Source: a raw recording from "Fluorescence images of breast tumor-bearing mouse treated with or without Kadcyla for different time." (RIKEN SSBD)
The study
Nude mice carrying xenografts of HER2-positive human KPL-4 breast cancer cells received indocyanine green-labelled Herceptin (ICG-Herceptin, an anti-HER2 antibody, 0.2 mg) by tail vein to label the tumour. Two days later (day 0) one mouse received 0.2 mg Kadcyla intravenously (trastuzumab linked to the tubulin inhibitor emtansine); a control mouse did not.

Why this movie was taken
This is the treated mouse, a live female BALB/c nude, with the tumour site imaged through the skin; a companion file shows the control. Left: bright field. Right: shortwave-infrared fluorescence of ICG-Herceptin (785 nm excitation, emission above 1000 nm). There are 4 frames, on days 0, 3, 6 and 9; whether day 0 was imaged before or after the injection is not stated. Frame order, panel pairing and mouse identity are inferred. The animal was repositioned each session and frames are not registered, so shifts are not tumour movement. Pixel size and recorded exposure are unknown; display contrast is fixed, but brightness may not be comparable between days and also depends on remaining probe.

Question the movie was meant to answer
Does the fluorescently labelled tumour site change in extent or signal over nine days after Kadcyla, and if so, how?

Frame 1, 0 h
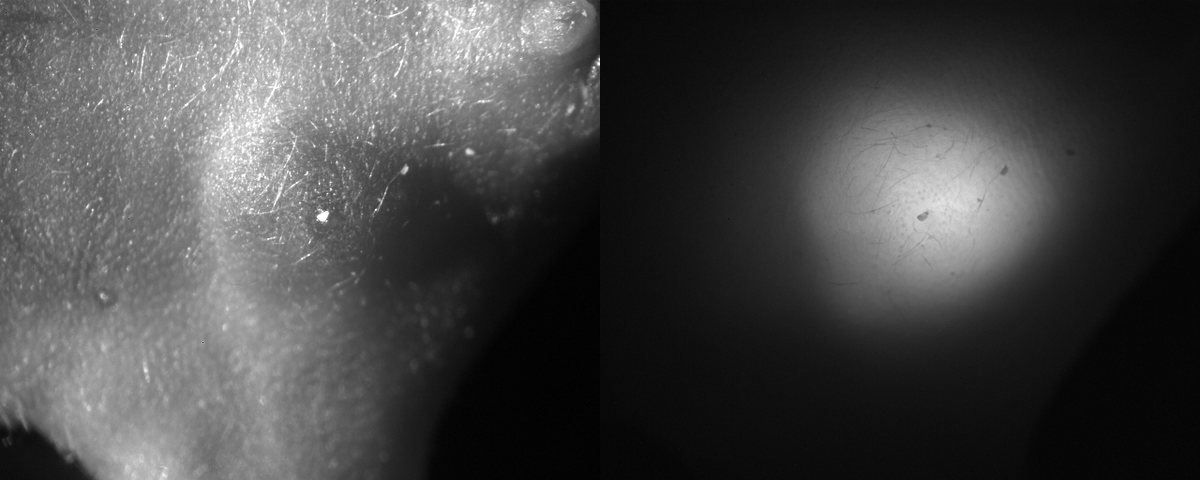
The system is a human breast tumour growing under the skin of a nude mouse, which lacks the T cells that would reject it. KPL-4 cells carry abundant HER2, a receptor tyrosine kinase that drives their growth and survival. ICG-Herceptin leaves the tumour's vessels and binds HER2, and over two days it has built up into one compact, bright region, while the surrounding tissue stays dim. The tumour is therefore perfused and holds antibody, probably through HER2 binding plus some passive retention in leaky vasculature. In bright field the site forms a raised mound whose far flank falls into shadow. Sparse hairs and skin flakes stand out dark against the glow, confirming that the light comes from beneath the skin; scattering softens its edge, so the glow only approximates the tumour margin.

Kadcyla carries the same antibody. In other work, HER2-bound Kadcyla is internalised and degraded in lysosomes, releasing a maytansinoid that blocks microtubule assembly, arrests cells in mitosis and leads to their death. The experiment asks whether the labelled mass then shrinks. Since the probe reports retained dye rather than living cells, clearance could also dim it. This frame is the baseline, with no drug response evident yet.

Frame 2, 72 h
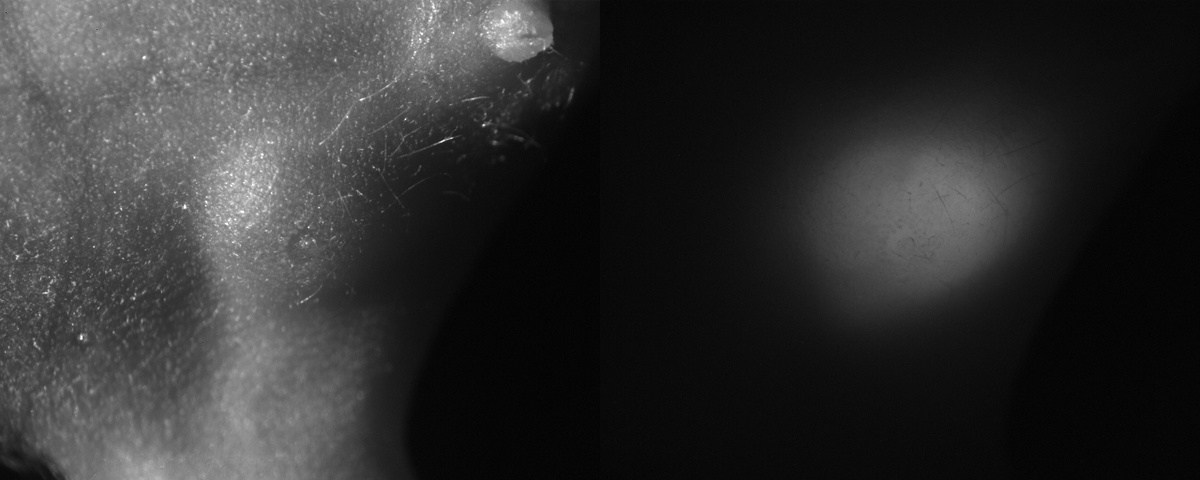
The tumour site has lost much of its ICG-Herceptin signal over three days but still holds the probe in one compact region, now roughly half as bright on the display and with a flatter centre. The surrounding tissue has dimmed too, which fits probe washing out of blood and interstitium, though an exposure difference could contribute. The untreated companion tumour shows no comparable fall at this time, so shared washout alone is a poor explanation, although that is one animal and its brightest part saturates the camera.

Within the tumour, some HER2 with its antibody is probably being internalised and degraded, although in cultured breast cancer cells most internalised trastuzumab recycles to the surface (PMC4058749), while unbound probe drains away. Kadcyla could add to the loss by killing cells, and it recognises the same HER2 site, so it may hinder released Herceptin from rebinding. The dimming alone cannot separate these causes.

Measured at half its own peak, the glow covers only about 9% less area, and the tumour still stands up as a mound, so clear shrinkage is not established. That does not exclude early drug action: in another HER2-mutant xenograft, cell death had already risen 48 h after Kadcyla (PMC9322551), and a mass can keep its outline while dead cells await clearance.

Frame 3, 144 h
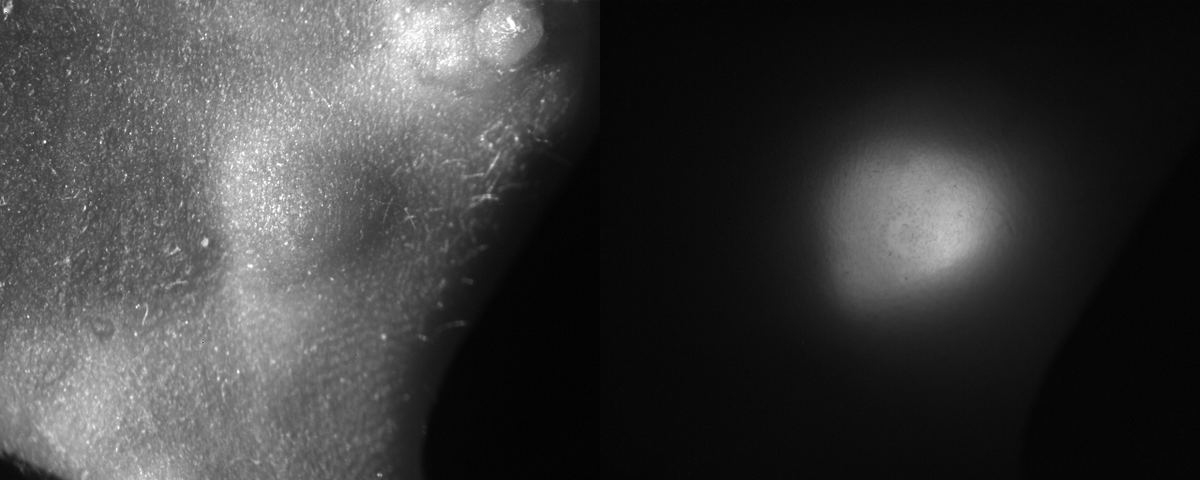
The labelled tumour region has now contracted: ICG-Herceptin occupies about 28% less area than at 72 h when each is measured at half its own peak, with a sharper, more angular margin. Because the glow is also brighter, at about 1.6 times the earlier peak, fading below the display limit cannot explain its smaller outline. In bright field the deep shadow on the far flank has lifted, leaving gentler relief, which fits a flatter tumour, though posture and lighting also changed.

Loss of tumour cells is a plausible cause. In another HER2-mutant xenograft, Kadcyla visibly shrank tumours within seven days (PMC9322551), and macrophages, which nude mice retain, can clear debris. That would draw the remaining labelled tissue together, but neither cell death nor clearance is resolved here. A different viewing angle could narrow the outline, and so could thinner overlying tissue, because less scattering blurs the glow less.

No second probe dose is described, so the brightening, strongest toward one side of the mass, probably reflects exposure, focus or less overlying tissue, perhaps with dye concentrated in a smaller mass. Dye chemistry is another candidate: ICG on trastuzumab is partly quenched and brightens when the conjugate is disrupted, probably after cells take it up (PMC3446396). Rising signal therefore need not mean more probe or more tumour cells.

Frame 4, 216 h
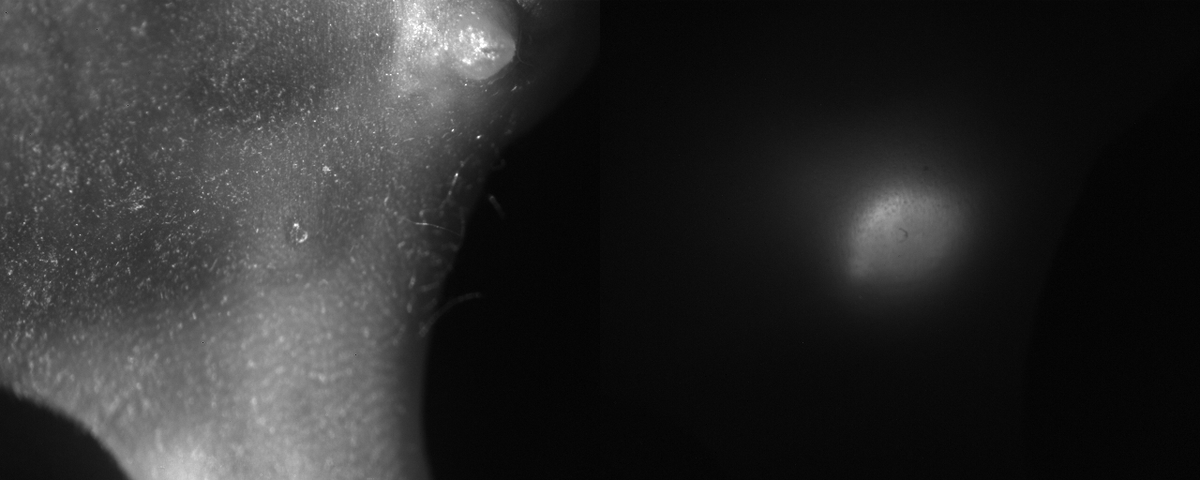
The tumour has regressed further: ICG-Herceptin now fills only about 40% of the area it did at 144 h, and the mound has almost flattened into the surrounding skin. A small ring-shaped skin mark, probably a nipple, also casts its dark outline on the glow, so the flattened skin does lie over the labelled tissue. The peak is about a fifth dimmer, but the area has fallen this far even when measured relative to each day's own peak, so dimming does not create the shrinkage. Together with the lost relief, this favours a smaller mass, although the animal's posture has changed. The brightest tissue is no longer central but forms a band along one margin, so the residue is uneven in depth or probe content.

Probably, emtansine-arrested cells have continued to die and be cleared faster than survivors divide, carrying probe away with them. Herceptin itself may contribute, by blocking HER2 signalling and recruiting macrophages and NK cells, which nude mice retain. The remaining glow may mark surviving HER2-positive cells, or dye trapped in debris and macrophages, so it proves neither residual tumour nor cure.

The untreated companion mouse keeps a raised mound on day 9, and its glow is no smaller than on day 0. That contrast supports an effect of Kadcyla, but one animal per arm cannot prove it.

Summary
KPL-4 cells display HER2, and ICG-Herceptin that had reached the tumour through its vessels marked it through the skin at 0 h as a broad, bright region under a raised mound. By 72 h the signal was about half as bright, but the region was only about 9% smaller in area at half its own peak. By 144 h it was brighter again, yet about 28% smaller than at 72 h and more angular, with gentler relief. By 216 h it was dimmer and occupied about 40% of its 144 h area, roughly a quarter of the starting area, while the mound had almost flattened.

Extent therefore fell throughout, while brightness went down, up and down. In other work, Kadcyla enters cells with HER2, releases its tubulin inhibitor after lysosomal degradation and kills cells through mitotic arrest and apoptosis (PMC4058749). In another HER2-mutant xenograft, cell death rose by 48 h and tumours regressed within seven days (PMC9322551). Such a course fits the late contraction, but neither cell death nor clearance is resolved here. Nude mice lack T cells but keep macrophages and NK cells, which could contribute.

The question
The labelled region shrank, slightly from 0 to 72 h and strongly by 144 and 216 h. The 72-to-144 h pair shows that dimming cannot explain the narrowing, because the region brightened. At 216 h the region is far smaller even relative to its own peak, and the lost bright-field relief supports a smaller mass, although posture differs.

The untreated companion tumour kept its mound, and its labelled area was about a fifth larger on day 9 than on day 0. Saturation on days 0, 3 and 6 makes that figure approximate, but the contrast supports a Kadcyla effect.

Signal is a poorer guide than extent, since exposure and tissue depth may vary, probe clears and ICG brightens when its antibody conjugate is disrupted (PMC3446396). Retained dye is not a count of living cells. One mouse per arm and four days, without an independent volume measurement, cannot prove the cause.

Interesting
First, the shrunken tumour still holds probe strongly: its peak at 216 h is about a quarter brighter than at 72 h. Surviving HER2-positive cells, dye-laden macrophages, dequenched ICG or thinner overlying tissue could explain this. Confidence is moderate for the brightness, low for the cause. Sections stained for HER2, human antigens and macrophages, compared with ICG location, would test it.

Second, the labelled region keeps a pointed corner on the same side at 144 and 216 h, foreshadowed by a faint bulge earlier, while its brightest part moves from one side of the overlying nipple-like mark to the other. Regression may be uneven, with this part better anchored, poorly reached by drug or slower to clear. The untreated tumour also has angular margins on some days, so a corner alone is not a sign of treatment, and skin can slide over the mass. Confidence is moderate for the shape, low for the cause. Registered three-dimensional imaging plus vessel, Kadcyla and cell-death staining would test it.

Third, a small ring-shaped mark overlies the tumour at 72, 144 and 216 h, clearest in fluorescence at 144 h; a bright flake sits at the same site at 0 h. A similar dark-ringed spot lies nearby in the first three frames, and the control mouse has similar marks. It is therefore probably a nipple over a graft in or near the mammary fat pad. Confidence is moderate. Close inspection, implantation records and skin histology would decide.

